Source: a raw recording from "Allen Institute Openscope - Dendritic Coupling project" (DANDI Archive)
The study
The authors image two depths of visual cortex at once in awake, head-fixed mice that can run on a wheel, to test whether coupling between apical dendrites and cell bodies of pyramidal neurons depends on how well visual input matches predictions.

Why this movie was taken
It is one of many recordings, not chosen for what it shows; here the natural movies play in their habitual forward direction. Female mouse 647715, 152 days old (Rbp4-Cre;Camk2a-tTA;Ai93), posteromedial visual area, GCaMP6f in layer 5 pyramidal neurons (brighter when calcium rises). Left: nominal depth 21 µm, aimed at apical dendrites. Right: 324 µm, aimed at cell bodies. Contrast is fixed but separate for each panel; a bright cell can ghost at the same spot in the other panel. 160 frames over 50.12 s, about 0.31 s apart, each averaging 3 raw frames (9.5 Hz), motion-corrected and denoised by the authors. Scale not recorded. Movies: 'flower' 0.7-9.7 s, 'Touch of Evil' 10.7-19.7 and 20.7-29.7 s, 'flower' 30.7-39.7 s, 'Touch of Evil' 40.7-49.8 s, with 1 s blanks between. Recorded running: about 45-63 cm/s until 17.5 s, 2-6 until 25 s, 28-34 until 30 s, then 54-65.

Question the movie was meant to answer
Does calcium activity in each plane change over time, and does it relate to the movies, the running or the other plane?

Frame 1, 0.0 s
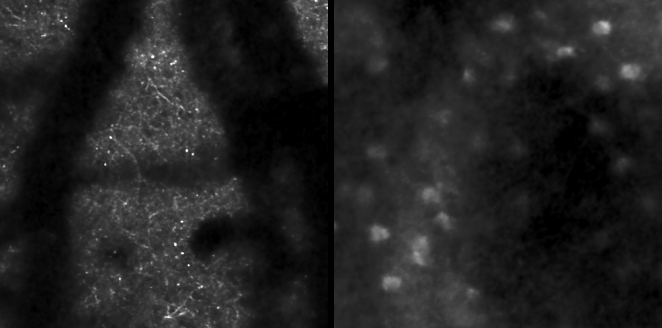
Layer 5 pyramidal neurons are being watched at their two ends: cell bodies a few hundred micrometres down, which sum input and fire the cortex's output, and apical tufts just beneath the pia, where long-range feedback and neuromodulatory axons arrive. From other work, sodium spikes travelling back up the apical trunk and calcium spikes started in the tuft can link the two compartments, and GCaMP6f reports the calcium that either brings in. The recording asks whether tufts and somata brighten together or apart as familiar movies play and running changes.

At this moment the mouse is running fast in front of a blank screen, with 'flower' due at 0.7 s. In the superficial plane, fine neurites and bright puncta, probably tuft branches and some axons, fill the tissue between broad dark bands, most likely pial vessels, whose blood absorbs light and holds no GCaMP. In the deep plane about a dozen somata stand out from a hazy neuropil, including the cluster in the close-up, while others are barely visible; the darker region beside them probably lies partly under vessel shadow. A single frame cannot separate firing from high resting calcium or strong expression, so this is only the baseline. Nor can any tuft branch be assigned to a particular soma.

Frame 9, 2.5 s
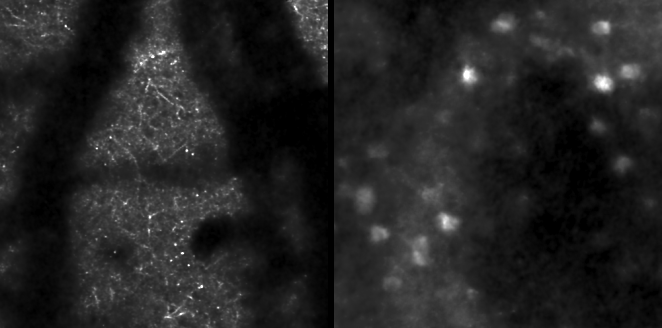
Individual layer 5 neurons fire at different moments after 'flower' begins, rather than the whole population rising together. Beside the dark region, one soma brightens by 0.9 s, stays raised and climbs again at 2.5 s, while its neighbour peaks near 1.6 s and then fades. Across the field another soma, dim until 1.6 s, turns bright by 2.2 s, probably after a burst of spikes, and a cluster cell follows by 2.5 s. Other somata that began bright dim, showing that some of the baseline signal was decaying calcium.

The tufts are also selective: one branch flares at 0.9-1.3 s and is back near baseline by 2.5 s, and a group of neurites near the narrow end of the tissue brightens from 2.2 s. That second event coincides with a somatic one, but coincidence cannot show they belong to one cell. Running stays fast, so staggered onsets fit tuning to successive movie content, though one presentation cannot exclude spontaneous firing.

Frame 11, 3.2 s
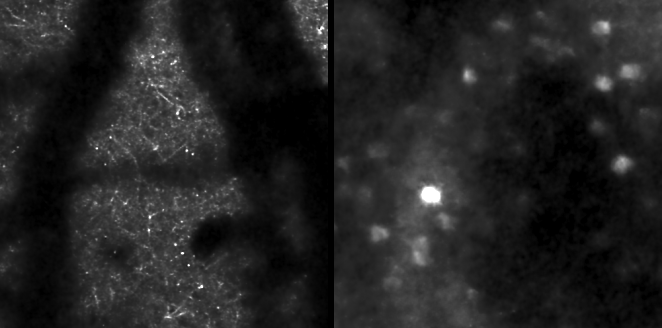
Activity passes to a different layer 5 neuron within the cluster. One soma, barely above the neuropil at 2.5 s, is bright by 2.8 s and clipped on the display at 3.2 s. GCaMP6f responds to a brief burst within about 0.1-0.2 s in other work, so a climb across both steps suggests firing that continued or intensified. Its cluster neighbour, bright at 2.5 s, is already fading, as is the soma across the field, probably as firing slows and calcium is cleared. Another soma beside the dark region brightens by 2.8 s and stays up.

Tuft activity also moves: the neurites near the narrow end dim along with the soma they rose with, while a curled neurite farther down that wedge and another group beyond the vessel brighten at 2.8 s. Those two rise in the same step as the soma beside the dark region, whereas the clipped soma keeps climbing as they weaken, so the first is the better partner. One coincidence still cannot show that they belong to one cell. Running stays fast, so speed alone does not explain these opposite changes.

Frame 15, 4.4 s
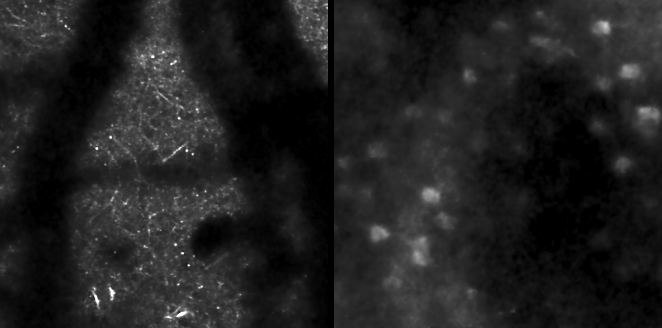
The clipped cluster neuron has probably stopped its strong firing: its calcium falls from 3.5 s onward, fast at first and then slowly, leaving the soma above its earlier level at 4.4 s. That fits extrusion and buffering with little new influx, although weak continued firing could also hold up the tail. Two neurons beside the dark region fade as well, and at 4.4 s another there, faint until 4.1 s, brightens sharply as it begins to fire.

In the superficial plane, two neighbouring short neurites and part of a third group across the same tissue all flare at 4.1 s and stay bright. Their shared onset suggests branches of one tuft, driven by a dendritic calcium spike or by backpropagating spikes, though separate cells with common input would look alike. No visible soma rises clearly with them, so the parent may lie out of view. A straight branch near the cross-vessel brightens at 4.4 s, with the new soma; one coincidence does not link them.

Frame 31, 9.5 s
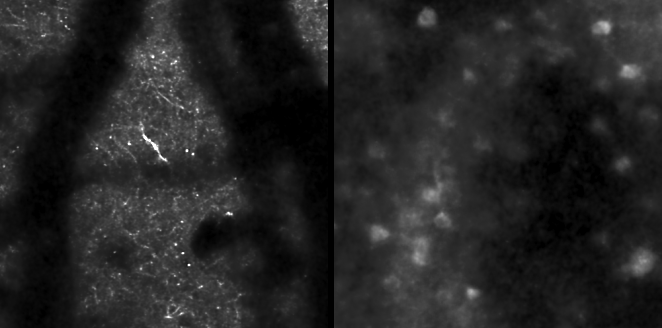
Layer 5 firing keeps passing between neurons as 'flower' nears its end. The edge soma that rose at 4.4 s is brighter at 5.4 s, when tissue directly beside it, probably a second cell body, also lights up; both are much dimmer by 6.9 s. A nearby soma, the one that rose at 2.8 s, peaks at 6.6 s and fades slowly, and one across the field peaks near 7.9 s. By 9.5 s three other somata have brightened, one ring-shaped, as expected if GCaMP is excluded from its nucleus.

In the superficial plane, the paired neurites are dim by 5.4 s. The straight branch rises at 4.4 and again at 5.4 s, each time with the edge soma, and is near baseline by 6.0 s; the soma's longer glow could reflect slower clearance in a larger compartment. The 6.6 s peak has a partner too: the curled wedge neurite and the group beyond the vessel, which rose with this soma at 2.8 s, flare again at 6.3-6.6 s. A repeated match favours one neuron over chance. The 7.9 s soma has no such partner. Between 8.5 and 9.5 s a neighbouring branch flares strongly, probably a dendritic spike or backpropagating burst, but three candidate somata preclude matching.

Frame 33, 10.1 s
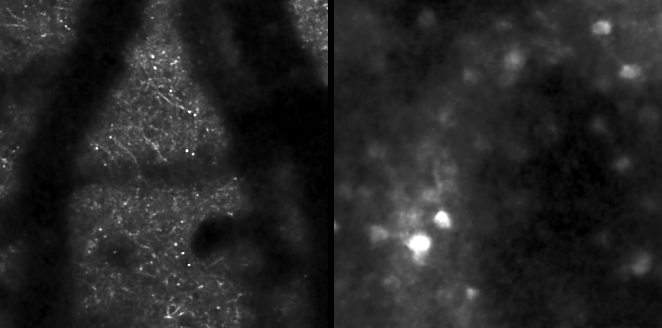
Two neighbouring layer 5 neurons in the cluster probably fire strong bursts just after 'flower' gives way to the blank at 9.7 s. Both somata change little by 9.8 s, then reach or approach display clipping at 10.1 s. One rises from the upper part of an elongated patch whose lower part stays dim, so that patch probably holds two cells. A soma nearer the dark region also brightens, while the ring-shaped one and the edge soma fade. This fits an offset response in a subset of neurons, through release from inhibition or a mismatch signal, but late movie content or spontaneous firing could do the same; the later blanks will test it. Running stays fast.

The flared tuft branch weakens by 9.8 s and is near baseline by 10.1 s, as the somata surge, so strong somatic activity has no matching flare there. A straight neurite in the same wedge brightens modestly at 10.1 s, but its parent is unknown.

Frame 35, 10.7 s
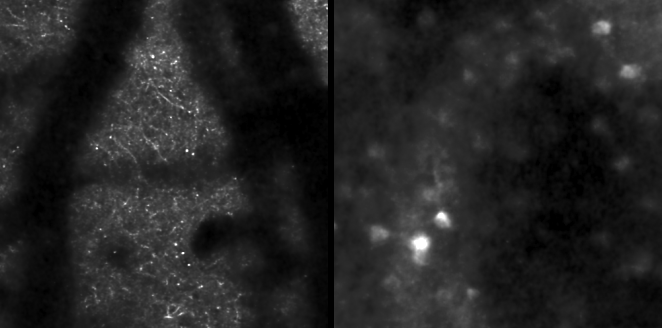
The two cluster neurons probably stop their strong firing before the blank ends: both somata stay near their peak at 10.4 s and are visibly dimmer by 10.7 s, as calcium clearance outpaces new influx. The brighter one remains clipped at its centre, so its true fall is hidden. A brief burst tied to the movie's offset would look like this, but so would a spontaneous one.

Around them, the ring-shaped soma, the soma nearer the dark region and one beyond it fade. The hazy neuropil dims as well, but only to about its level at 9.5 s: it climbed through the end of 'flower' and peaked at 10.1 s, inside the blank, so losing visual drive cannot alone explain its course. The vessel shadow dims in step, so much of the haze is probably scattered or out-of-focus light from active cells. Two somata across the field hold nearly steady, which argues against a plane-wide loss of focus.

The straight tuft neurite weakens by 10.7 s, while most superficial neurites change little, so the deep decline has no broad tuft counterpart. 'Touch of Evil' is only starting; no response to it is evident.

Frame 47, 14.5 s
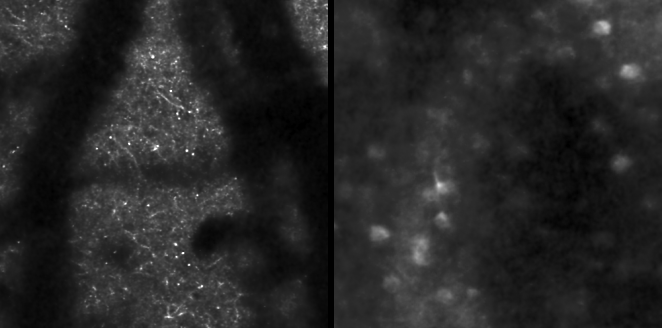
Different layer 5 neurons in the cluster fire in turn as 'Touch of Evil' begins. The compact soma that had dimmed late in the blank surges back to clipping by 11.3 s, 0.6 s into the clip, so it probably fired a second burst; one showing cannot tell whether the end of 'flower' and the new clip drive it separately. Its partner in the elongated patch keeps fading, so their earlier pairing breaks. By 12.0 s a neuron just beyond the compact one brightens, dims, then flares more strongly at 13.9 s before falling by 14.5 s. The thin process leaving its soma, probably a dendrite, brightens with it both times, as expected if spikes invade its nearest branch.

In the superficial plane, neurites in two areas separated by vessels flare at 13.9 s and mostly fade by 14.5 s, matching this neuron's second burst. They do not rise with its dimmer first burst, so either common input or coupling that needs a larger burst could explain the match.

At 14.5 s a soma beyond the dark region brightens, and the curled wedge neurite and the group beyond the vessel light up with it, as they did at 2.8 and 6.3 s. A third match makes it likely that they are parts of one neuron.

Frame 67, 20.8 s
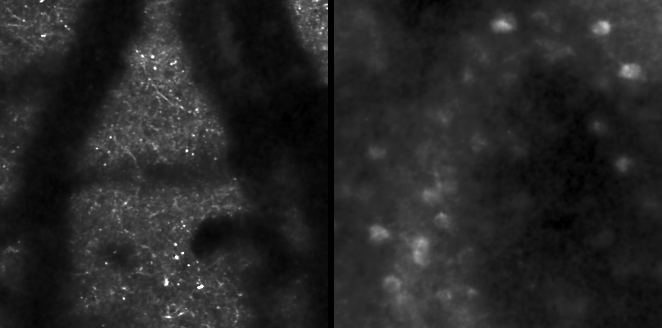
The layer 5 neurons keep firing in turn even as the mouse slows from fast running to 2-6 cm/s after 17.5 s, so losing running does not silence them all. The compact soma flares again at 15.8 s, 5.1 s into the clip, then declines through 20.8 s, while the dendrite-bearing neuron fades by 16.7 s. Both declines begin before the mouse slows and resemble calcium clearance.

A soma at the lower edge of the cluster brightens sharply at 18.9 s, 8.2 s into the clip, peaks at 19.2 s and is weaker by 20.8 s. Several short branches below the cross-vessel flare from 18.6-18.9 s and fade by 19.9 s, so soma and branches may be one neuron, with calcium cleared faster in the thin branches. The compact neuron shows no new surge as this clip ends, so it has no general offset response, although the movie and running state differ. A soma across the field, barely visible at 19.9 s, is bright at 20.8 s, only 0.1 s into the repeated 'Touch of Evil', so its firing probably began during the blank.

Two short tuft neurites and puncta near the curved vessel are also bright at 20.8 s. Shared input, arousal or tuft-soma coupling could explain this match.

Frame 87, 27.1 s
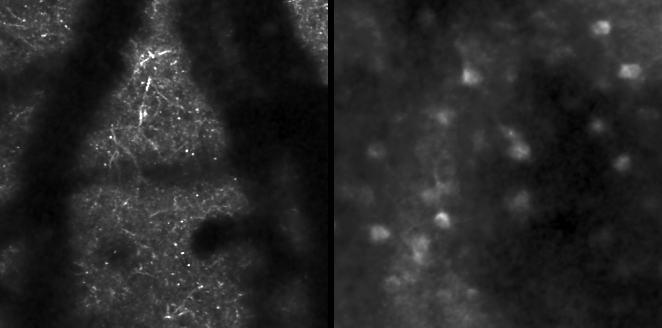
Several layer 5 neurons probably follow the content of 'Touch of Evil', because two repeat their earlier timing in this second showing. The compact soma jumps at 21.1 s and clips by 21.4 s, 0.4-0.7 s into the clip, and flares again at 25.8 s, 5.1 s in; in the first showing it rose 0.6 and 5.1 s in. The dendrite-bearing neuron brightens strongly, with its process, at 23.6 s, 2.9 s in, against 3.2 s before. Its earlier flare, 1.3 s in, has no clear repeat, and it adds a burst at 25.5 s. Most of these responses come while the mouse runs slowly, so fast running is not required, though two showings cannot exclude chance.

The tuft neurites that flared with the dendrite-bearing neuron at 13.9 s flare again at 23.6 s but hardly at 25.5 s, when its soma is less bright. A soma beyond the dark region also peaks at 23.6 s, but it was quiet at 13.9 s, so the dendrite-bearing neuron is the likelier parent. Neurites on both sides of a vessel flare at 24.9 s with a broad soma beside the dark region; both fade by 26.2 s. At 27.1 s, different branches near the narrow end light up with two other somata, one showing a bright process, leaving the parent unresolved.

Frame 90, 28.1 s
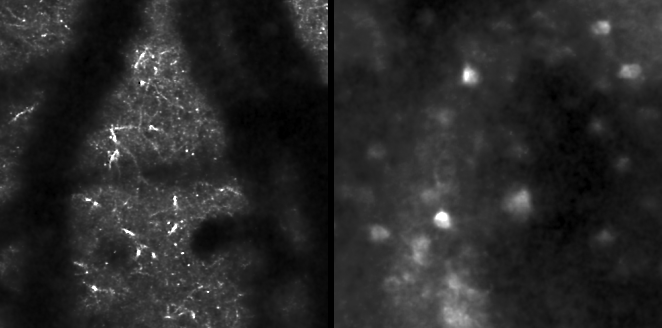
The layer 5 tufts produce their most widespread event so far: at 28.1 s about a dozen short branches brighten together on both sides of the cross-vessel, a few having begun faintly at 27.7 s. The fine background between them barely changes, which argues against a focus shift. At least two neurons' tufts are probably active at once. The wedge branches, with one beyond a vessel, are those that flared at 24.9 s with the broad soma beside the dark region, which brightens again now. The branches below the cross-vessel were silent then, and they rise with a patch at the cluster's lower edge. Dendritic calcium spikes or backpropagating bursts could fill each tuft, and shared input could synchronise the cells.

The narrow-end branches strengthen at 27.4 s with the soma nearest the top of the cluster, then fade while that soma stays bright. The same branches and soma rose together at 2.2-2.5 s, so they are likely to be one neuron; the other candidate soma is already fading at 27.4 s. The compact neuron clips at 27.7 s, before the widespread tuft flare. Running stays at 28-34 cm/s, so speed alone does not explain these separate onsets.

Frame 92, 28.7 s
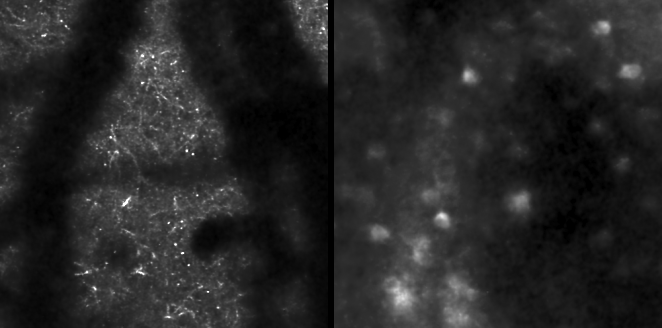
The widespread tuft event ends almost as synchronously as it began: its branches stay bright at 28.4 s, then most are near baseline by 28.7 s. The wedge group and the group below the cross-vessel, probably from different neurons, switch off together, so common input or a shared network burst may have driven both. The broad soma beside the dark region peaks at 28.4 s and is dimmer at 28.7 s, as is the patch at the cluster's lower edge; their slower fall fits slower calcium clearance in thicker compartments. The compact neuron and the upper soma simply keep fading.

Firing then passes to another group at the cluster's lower edge, including a cell beside a faint ring-shaped soma, which brightens sharply at 28.7 s. A short neurite beneath the cross-vessel and several branches lower in that tissue light up or strengthen at the same step, 8.0 s into the clip. The same branches flared with the same soma near 18.9 s, 8.2 s into the first showing. That repeat suggests both that movie content helps drive this cell and that soma and branches belong to one neuron.

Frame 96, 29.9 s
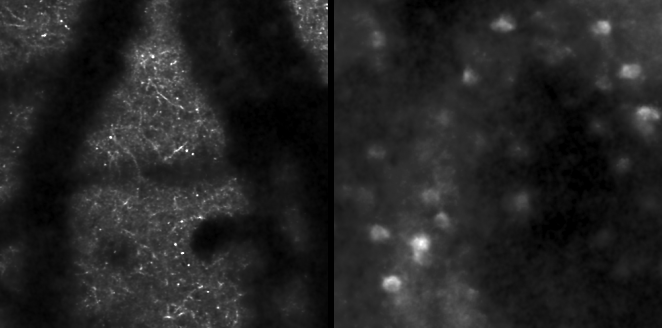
Two cluster neurons probably fire strong bursts before 'Touch of Evil' ends. The upper cell of the elongated patch and the formerly faint ring-shaped soma both brighten at 29.0 s, clip at 29.3 s and then fade, the patch cell faster. Both are already falling before the 29.7 s blank, so this is no offset response, which weakens that reading of the patch cell's 10.1 s surge. The superficial plane shows no comparable flare at 29.3 s, and the short neurite beneath the cross-vessel is nearly back to baseline, so these bursts have no clear tuft counterpart.

Activity then passes to other neurons: one far across the field by 29.6 s, and the edge soma of 4.4 s, faint then, strongly by 29.9 s. The straight branch just above the cross-vessel brightens with the edge soma, as it did at 4.4 and 5.4 s. A third rise together makes it likely that they are one neuron. The blank and the coming acceleration could have triggered its firing, but neither accompanied the earlier rises.

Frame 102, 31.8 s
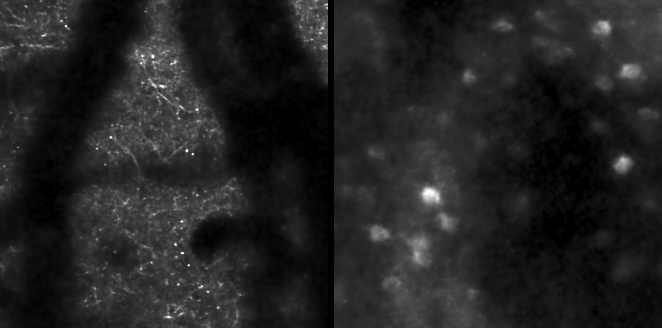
Layer 5 firing quiets through the blank, then passes to two different neurons after 'flower' returns at 30.7 s. The cells active before the blank, including the patch cell, the ring-shaped soma and the edge soma, fade without any clear new somatic surge by 30.6 s. That weakens a general offset response, and faster running does not lift the population either. The straight branch above the cross-vessel falls faster than the soma it rose with, as at 5-6 s.

Beyond the dark region, a faint soma is bright at 31.2 s and near clipping at 31.5 s; it also rose, more weakly, 0.6 s into the first 'flower'. A cluster soma then jumps from near neuropil level to clipping at 31.8 s, probably a fresh burst. It is the cell that clipped at 3.2 s, but it now starts 1.1 s into the clip instead of 2.1 s, so content alone does not fix its timing.

In the tufts, puncta flare at 31.2 s near the wedge's edge and beyond a vessel; a long neurite in the tissue across the other vessel follows at 31.5 s. The first two groups rose with this same soma at 2.8, 6.3 and 14.5 s, so they are probably its tuft.

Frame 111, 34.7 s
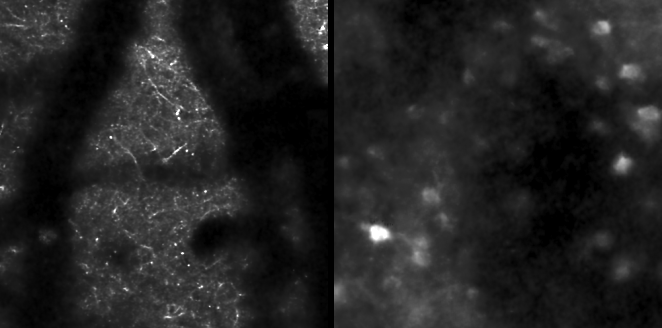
Two distinct sets of tuft branches become active in turn, so calcium switches between dendritic groups while fast running continues. The long neurite in the wedge and short pieces beyond it begin to brighten by 32.8 s, peak at 33.1 s and are near baseline by 33.7 s. A soma beyond the dark region rises and peaks with them, at 33.1-33.4 s, then fades slowly. It is a likelier parent than the one peaking at 32.8 s, which was strongly active at 2.5 s without these branches. At 33.7-34.0 s a curled wedge neurite and separate branches below the cross-vessel light up, fading by 34.7 s; only a small soma rises modestly with them.

Several somata repeat their timing in the first 'flower'. The soma peaking at 32.8 s is 2.1 s in, against 1.8 s before, and a cell beside the compact neuron peaks 1.8 s in both times. By 34.7 s the edge soma, the tissue beside it and the straight branch brighten together, 4.0 s in against 3.7 s before. These repeats support content-driven responses, and soma and branch again behave as one neuron. A cluster soma, steady until 34.0 s, also clips, with branches elsewhere that could be its own.

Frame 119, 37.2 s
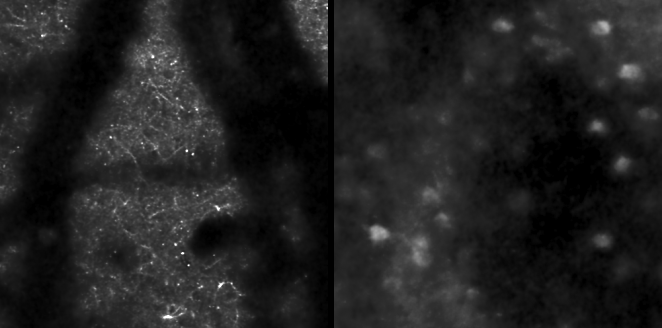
A cluster neuron probably fires its strongest burst here: its soma, already clipped at 34.7 s, swells on the display and its nearby processes brighten at 35.0 s, before calcium falls steadily to 37.2 s. Short tuft branches below the cross-vessel flare at that same step and are near baseline by 35.6 s. This fits coupling to a large burst. The straight branch follows the edge soma and the curled wedge neurite follows its own soma beyond the dark region, but a patch at the cluster's lower edge also brightens, so shared input remains possible. The round patch over the superficial vessel is probably this soma's ghost. The straight branch again drops sooner than the edge soma.

Three other somata are bright by 36.9 s, near and beyond the dark region and across the field. The one across the field peaks 6.2 s into 'flower', against 5.9 s in the first showing, so movie content probably drives it. The one nearest the edge soma is not the neighbour that peaked at 6.6 s, which stays quiet now. Branches beside the curved vessel and lower in that tissue strengthen at 37.2 s, after these somata, leaving their parents unresolved.

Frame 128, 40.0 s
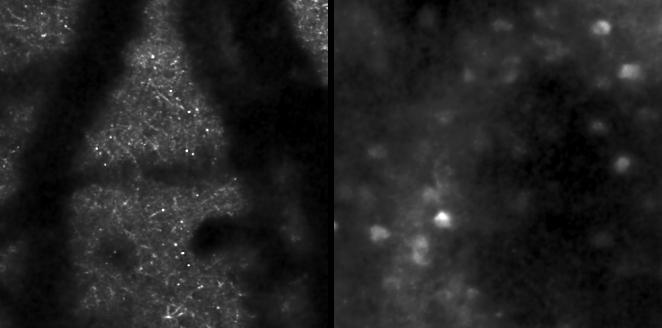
A group of tuft branches and a patch at the cluster's lower edge become active together: both rise at 37.8 s, peak at 38.1 s, weaken by 38.5 s and are near baseline by 39.1 s. The same branches below the cross-vessel and the same patch took part in the widespread event at 28.1 s. The wedge branches tied to the broad soma stay dark now, so that earlier event probably joined at least two tufts, and this set is likely one neuron's. The patch is diffuse, so its soma may lie out of focus. A soma across the field also brightens at 38.1 s, but it has fired often without these branches; it repeats its 7.9 s peak of the first 'flower'.

A soma beyond the dark region peaks next, at 39.1 s, and its usual partners, the curled wedge neurite and the group beyond the vessel, flare with it.

At 40.0 s, 0.3 s after 'flower' ends, the compact neuron jumps to clipping, probably from a fresh burst, without a comparably strong tuft flare. It surged 0.4 s after the first 'flower' too, so it may respond to this clip ending, or to its last scenes. The elongated patch's upper cell does not repeat its surge.

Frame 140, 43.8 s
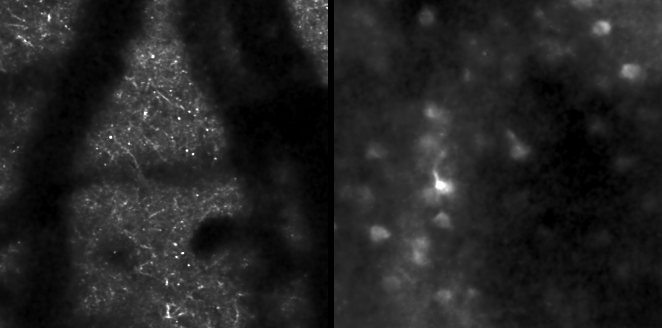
The two cluster neurons repeat their sequence of firing as 'Touch of Evil' returns at 40.7 s, good evidence that movie content helps time them. The compact soma fades through the blank, then clips at 41.3 s, 0.6 s in, close to its time in both earlier showings.

The dendrite-bearing neuron and its process brighten at 41.9 s, fade by 43.2 s and flare again at 43.8 s, 1.2 and 3.1 s in. The first showing had both bursts; the slow-running second clearly had only the later one, so running may boost the earlier response.

Short tuft neurites in areas separated by vessels brighten at 43.8 s, as they did at 13.9 and 23.6 s, each about 3 s into the clip. At 41.9 s only one of them responds, weakly, although the soma and its process are then almost as bright. Burst size alone may therefore not decide whether the tuft joins in; tuft input at that moment of the movie could help. Two other somata, one with a process, also rise at 43.8 s; a wedge neurite that brightened with the process-bearing cell at 27.1 s brightens with it again, so some of the tuft signal is probably its own.

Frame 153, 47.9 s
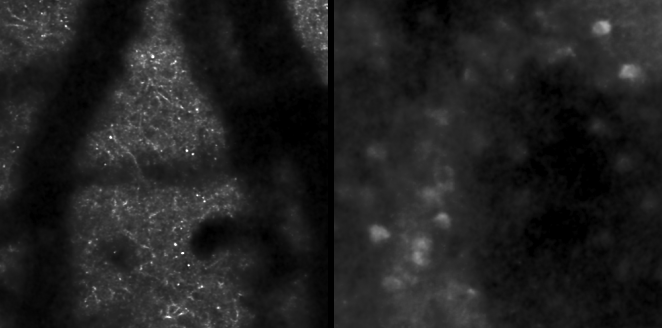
The tufts produce a strong, brief event with no clear somatic partner. At 44.4 s, lengths of neurite on both sides of the cross-vessel, including the curled wedge neurite, flare to clipping, then return close to baseline by 45.1 s. The same branches lit up together at 34.0 s, and a set that recurs as a whole suggests one neuron's tuft, probably during a dendritic calcium spike or backpropagating burst.

No soma clearly rises then: the dendrite-bearing neuron and the process-bearing cell near the dark region are already falling, and a small soma at the field's edge rises only slightly afterwards. In layer 5 of primary visual cortex, only about 1% of tuft events lacked a somatic one [PMC6974354], so the parent more probably lies outside the field or in shadow than that the spike stayed in the dendrites.

The cluster then quiets despite fast running and the continuing movie. The compact neuron rises only slightly at 45.7 s, 5.0 s into 'Touch of Evil', where it flared strongly in both earlier showings, making this response less reliable than its early one.

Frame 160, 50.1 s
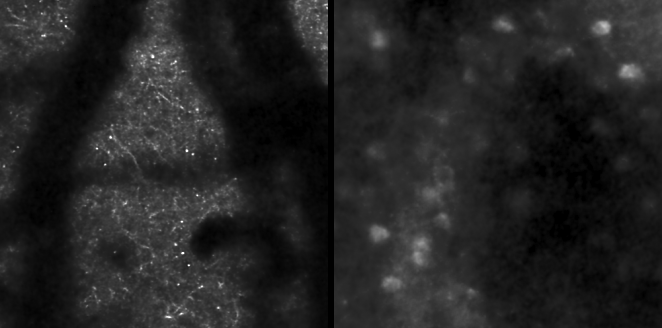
A few layer 5 neurons fire as the last 'Touch of Evil' ends. The ring-shaped soma at the cluster's lower edge begins brightening by 49.2 s, peaks at 49.8 s and is dimmer at 50.1 s, so its probable burst starts before the 49.8 s blank. It clipped 8.6 s into the second showing, so late movie content may drive it. Across the field, one soma rises from 49.5 s and is brightest at 50.1 s; it also rose as the second showing ended. Another lights up only at 50.1 s, too late to separate offset from final scenes, though it had risen 8.9 s into that showing.

The patch at the cluster's lower edge brightens at 48.2 s, to about a fifth of its 38.1 s rise, and its usual branches stay dark. In layer 5 of primary visual cortex about 40% of somatic events, mostly small ones, fail to reach the distal tuft [PMC6974354], so this does not break the pairing. No tuft branch flares strongly by 50.1 s.

Overall, repeated timings favour movie content as one driver, running clearly does not set the whole pattern, and the same branches returning with the same somata make tuft-soma coupling likely, though unequal from burst to burst.

